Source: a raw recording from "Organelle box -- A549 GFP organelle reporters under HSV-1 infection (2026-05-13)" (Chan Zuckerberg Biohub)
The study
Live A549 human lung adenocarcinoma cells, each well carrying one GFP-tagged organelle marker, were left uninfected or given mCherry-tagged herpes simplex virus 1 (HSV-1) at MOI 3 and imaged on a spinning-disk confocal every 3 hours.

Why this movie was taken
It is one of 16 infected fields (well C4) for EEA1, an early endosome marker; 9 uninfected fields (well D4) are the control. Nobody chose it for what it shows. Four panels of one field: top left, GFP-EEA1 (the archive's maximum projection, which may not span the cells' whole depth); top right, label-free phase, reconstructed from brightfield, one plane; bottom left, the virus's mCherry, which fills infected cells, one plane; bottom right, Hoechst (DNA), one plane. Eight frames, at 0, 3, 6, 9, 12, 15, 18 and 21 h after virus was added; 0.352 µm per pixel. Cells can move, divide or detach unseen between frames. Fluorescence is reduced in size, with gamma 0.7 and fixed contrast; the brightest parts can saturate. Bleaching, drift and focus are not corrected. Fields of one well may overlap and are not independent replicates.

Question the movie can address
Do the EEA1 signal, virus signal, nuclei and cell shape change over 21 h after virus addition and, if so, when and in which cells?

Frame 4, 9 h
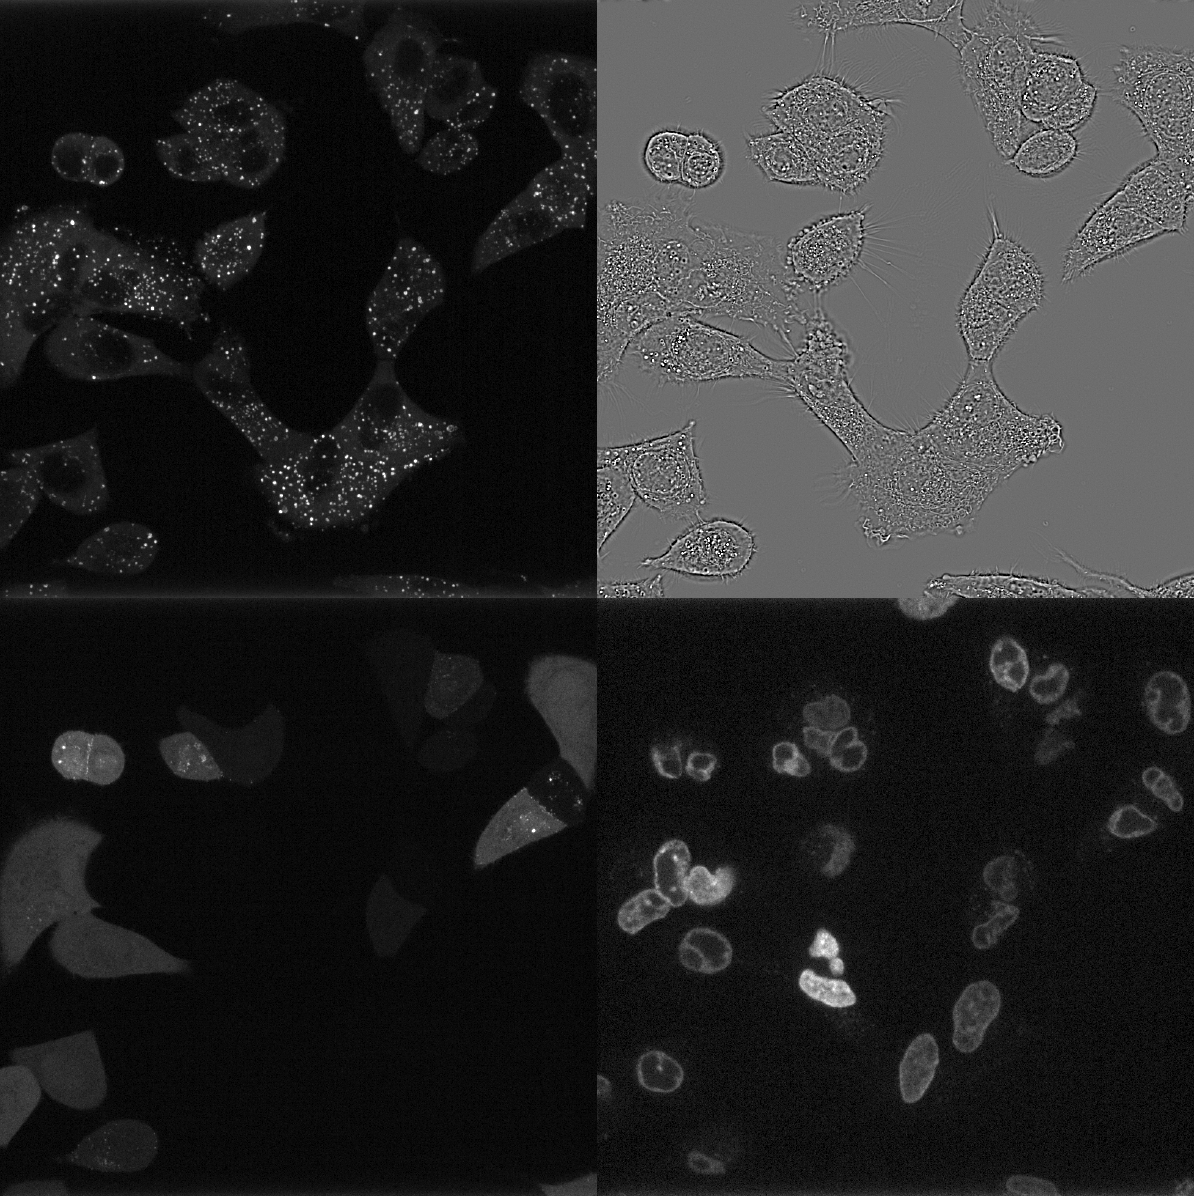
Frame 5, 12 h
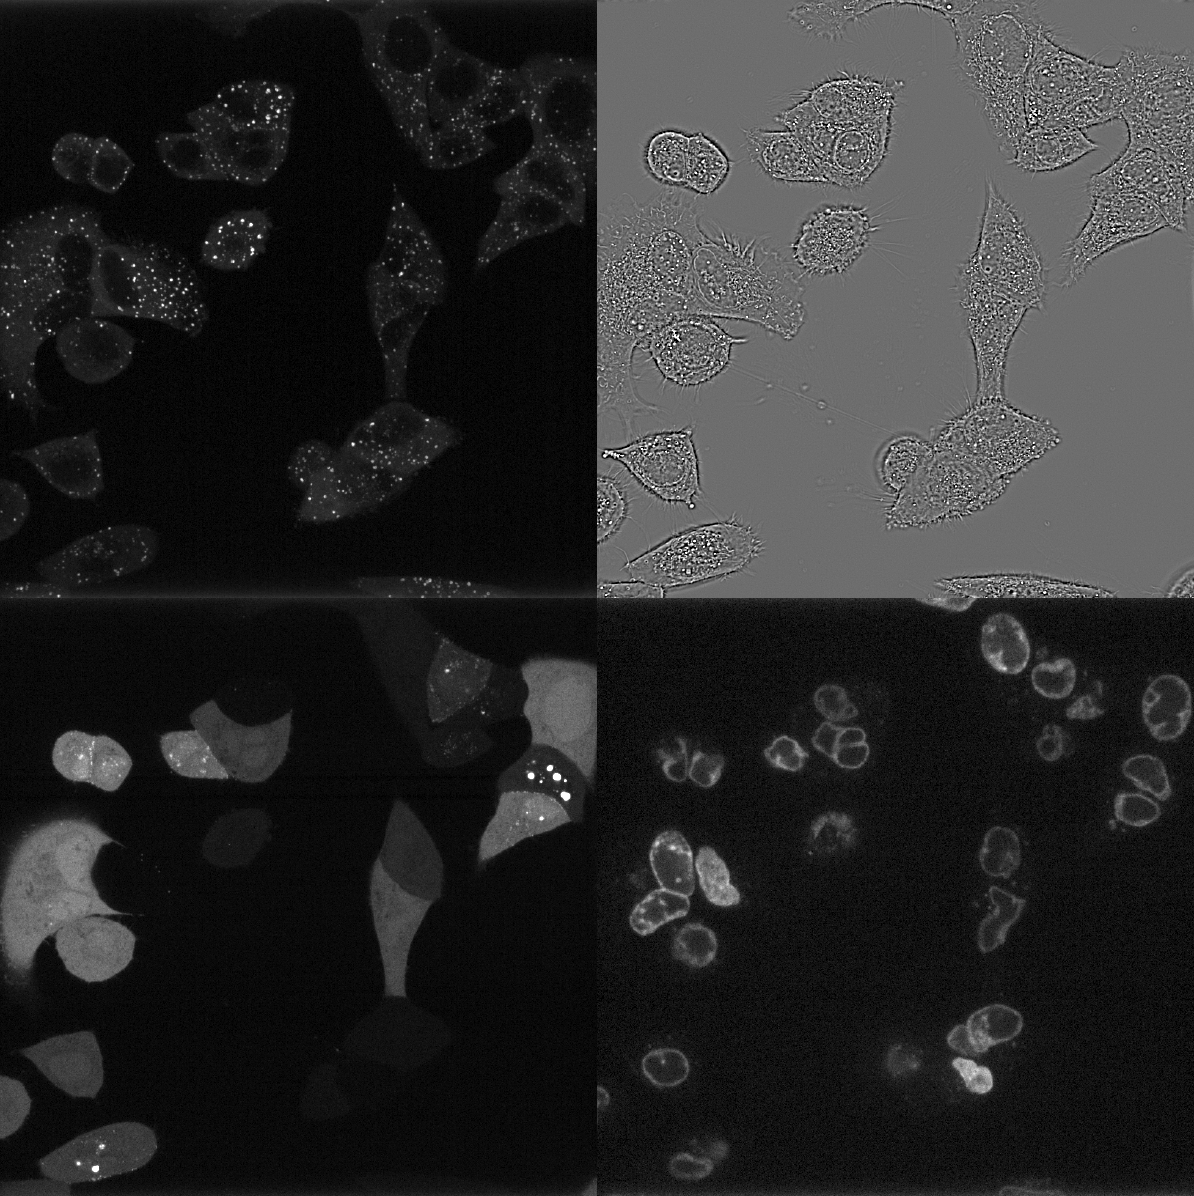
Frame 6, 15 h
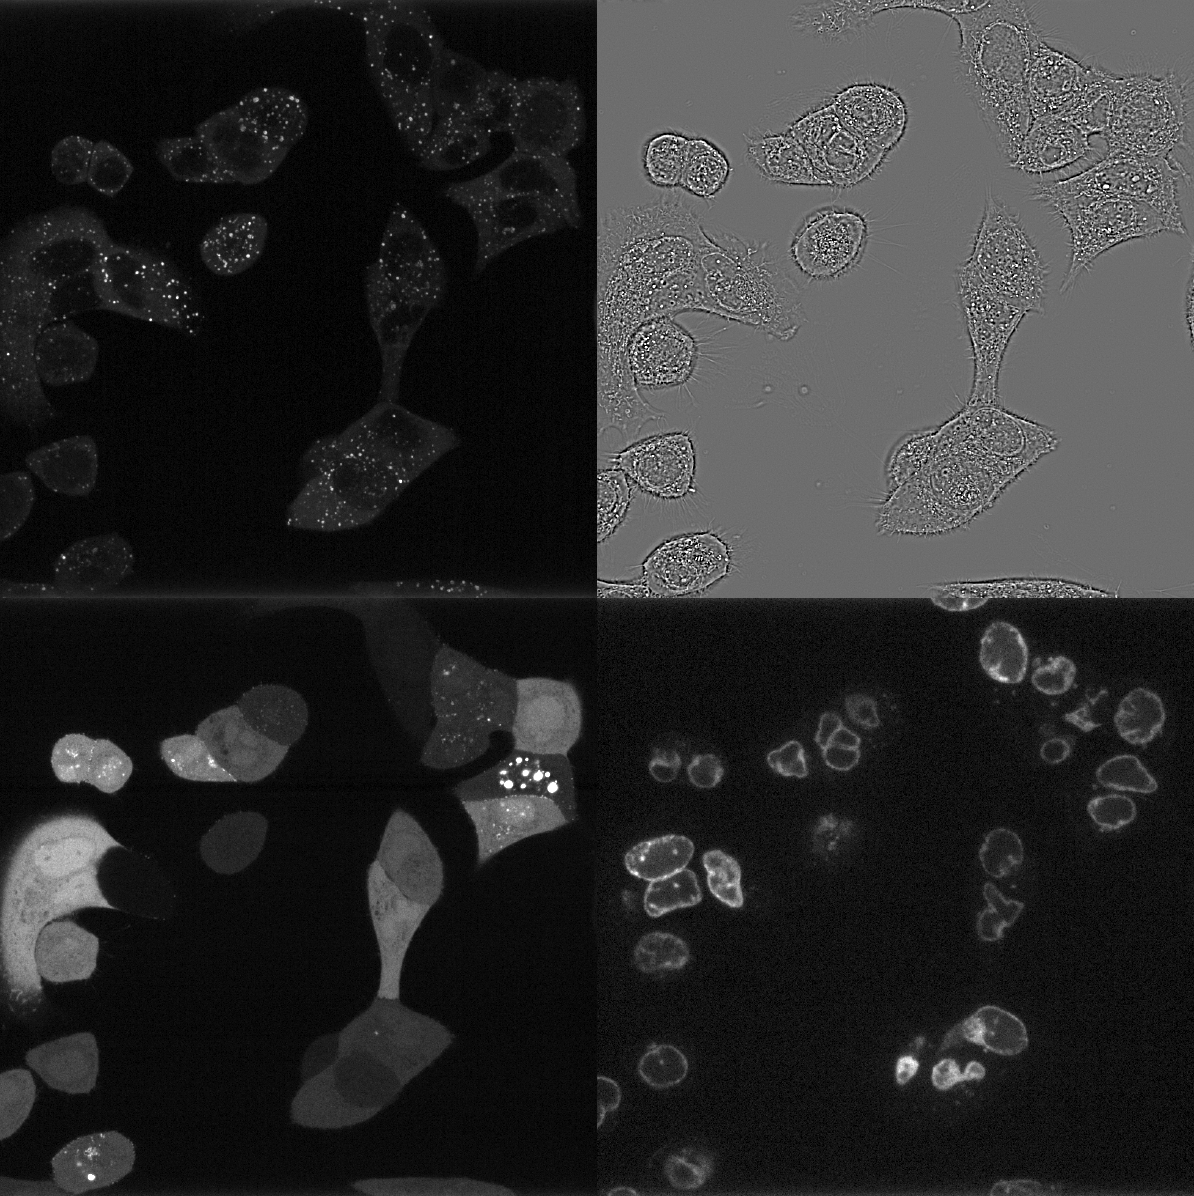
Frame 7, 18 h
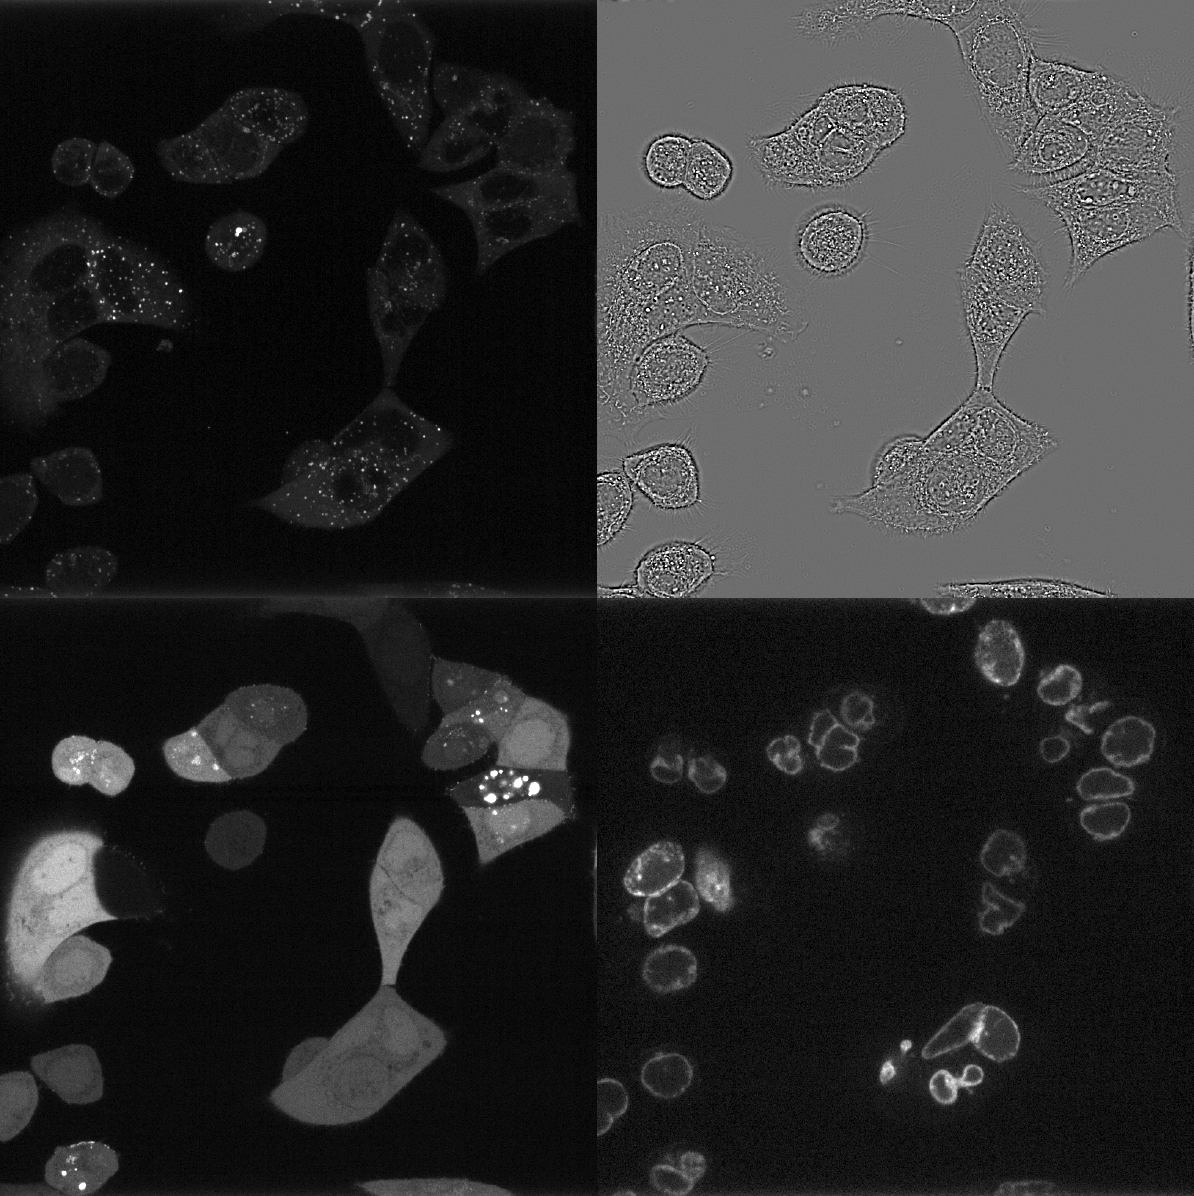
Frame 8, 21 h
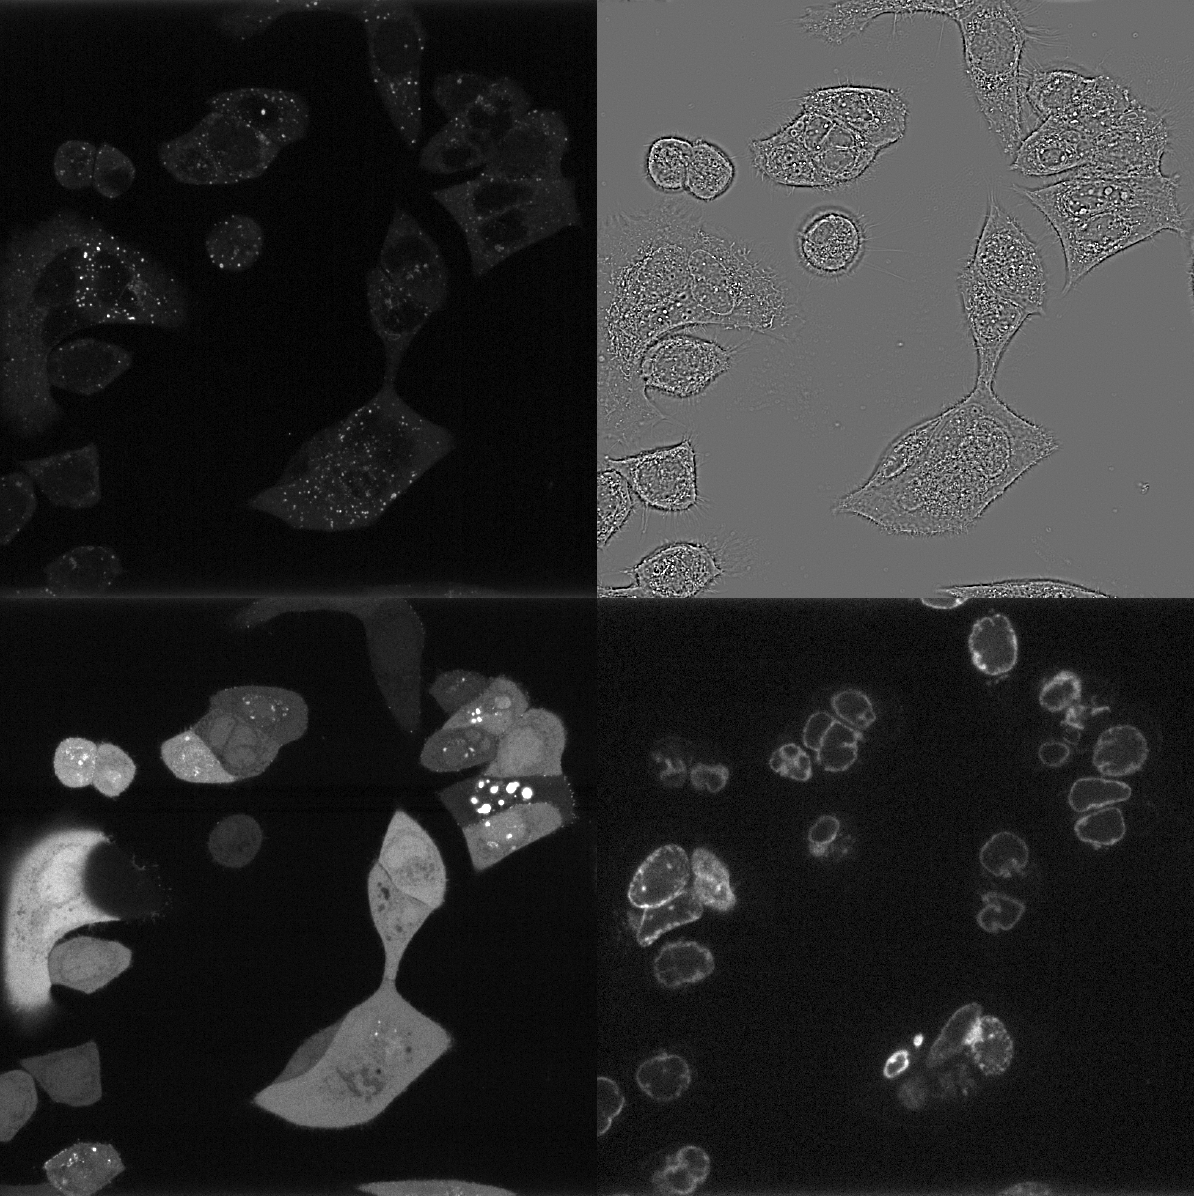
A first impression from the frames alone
A round body with compact chromatin equalises in mCherry with the enclosing binucleate cell, then vanishes. Seen: at 15 h the profile is about half as bright as the surrounding cell; at 18 h it is nearly equal with its outline still present; at 21 h the outline is gone and irregular mCherry-excluding pockets remain where it lay. Established: HSV-1 glycoproteins can fuse cells in some strains, and epithelial cells can engulf neighbours. Inference: a cell-in-cell event followed by breakdown, delayed fusion of an overlapping cell, or overlap and departure. Equalisation before the border disappears would be unusual for simple digestion and suggests either a small fusion pore or independent reporter rise.

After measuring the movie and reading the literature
Late-infected overlapping cell catches up, then fades
A small cell lying on, under or inside a larger herpes-infected cell becomes nearly as red as its neighbour, as separate touching cells in the same field also do, so this does not show mixing; why its outline is gone three hours later cannot be settled from one image plane.

Not shown first: whether the small cell was above, below or inside its neighbour, and whether they fused. Both need z-sections, and the mCherry and Hoechst are single slices. This is one event.

The lower cluster contains a large cell with two nuclei (AB), a small cell stuck to its outside (D), and a round cell (C) within AB's outline, with two joined bright nuclei. C probably came from the bright-nucleus cells up and left at 9 h; the link across 3 h is inferred.

The brightness change is real. C is 0.39, 0.52 and 0.87 as bright as AB at 12, 15 and 18 h after undoing the display gamma, with a thin dark rim at 18 h. At 21 h the rim is gone and irregular mCherry-poor pockets remain. Full enclosure is not shown: C divides AB's mCherry edge to edge at 12 h and reaches the free edge at 15 h.

The equalisation does not need mixing. The upper spindle in the same field is two touching cells whose ratio goes 0.39, 0.62, 0.90, 1.17, with a dark border still visible at 18 and 21 h; the late cell overtakes its neighbour. A second pair goes 0.14 to 0.70 with its border. D, outside AB, also gains nearly as much as C from 15 to 18 h. One late starter followed in each of two other fields catches up partly while keeping its border. Not every neighbour does: several of 12 fixed-spot pairs diverge. Onset differences above 3 h between HSV-1-infected cells are published, so a late starter catching up is ordinary.

The loss of the outline stays open. For C leaving the plane: one of its nuclear patches is blurred at 21 h while D's nucleus stays sharp, and pockets near D's brightness persist. Against this: an AB nucleus also lost sharpness, and the faint patch at C's old site did not score as blurred. One patch lies outside C's old outline in host-bright cytoplasm, and the GFP haze became more even, as fusion predicts. AB may itself be a fusion product. I put leaving or thinning in the plane at 55% and late fusion or membrane breakdown at 35%.

A single slice could by itself have produced the disappearance; the GFP haze is a projection and cannot decide; 3 h gaps hide the transition. No matching merger was seen by eye in 3 other infected movies; controls carry no mCherry. The record describes none of this, and A549 was listed among lines without evident engulfment. The archived phase and GFP stacks at 15-21 h are the test to run.

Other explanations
(a) C fused with AB, or its membranes broke, between 18 and 21 h: about 35%. For: rim lost; nuclear patch at (312,497) outside the old outline with mCherry 313 against host 324; GFP haze more even, 76, 68, 52 in the host and 36, 32, 43 at C; AB's two nuclei were in separate-looking cells at 3 h and together by 12 h, so AB may be a fusion product. Against: the nucleus is out of focus while mCherry is one slice; pockets persist; no matching merger in 3 other fields. Host dip on mixing is untestable because expression rises.
(b) Small pore with intact border by 18 h: about 3%. Matching courses without a pore are seen in a check.
(c) Engulfment and digestion: about 5%. C gains mCherry and keeps clear nuclear rims at 18 h; full enclosure not shown.
(d) C moved beside AB or detached: about 2%. No extra body beside AB at 21 h, but detachment between frames is not excluded.
(e) Gamma or saturation artefact for the equalisation: rejected; linearised, ROI mean grey levels below 120 of 255.
The one-fifth leak model (C minus D is 0.33, 0.23, 0.21 of AB) is a fit to one pair with an unproved twin and misses 12 h; it is no longer needed.

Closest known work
Nearest opened: PMC5671993 (passages). HSV-1 mCherry time-lapse at MOI 5; onset differs by more than 3 h between cells. Same: staggered independent rise. Differs: no overlapping cells in the passages read. Left as new: only the unresolved loss of one inner outline.
PMC6076230 (opened, passages): entosis in cancer lines; A549 listed among lines without evident engulfment; no virus in the passages read.
PMC13556964 (opened, passages): review of syncytium-forming HSV-1; wild-type virus forms syncytia after salubrinal treatment; no inner-cell fusion in the passages read.
PMC11059358 (opened): entosis review; the words searched returned only references.
PMC3312246 (abstract only): phagocytosis-like herpesvirus entry into ocular cells.
PMC7822940 (abstract only): vacuolar pH in cell-in-cell death; no virus in the abstract.

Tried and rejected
Full host rim by sector profiles: absent on the right at 15 h. Host dip: swamped by expression. GFP haze as second dye: not decisive because it is a maximum projection with thickness and bleaching effects. Fixed-spot series for 12 neighbouring pairs: mixed, several diverge (e.g. 0.93 to 0.24; 0.47 to 0.18) and several jump as cells move, so catching up is not universal and is claimed only for the late-starting pairs followed. Sharpness ratio: a rough measure, noise-prone in faint patches. Z-stack: not available here.

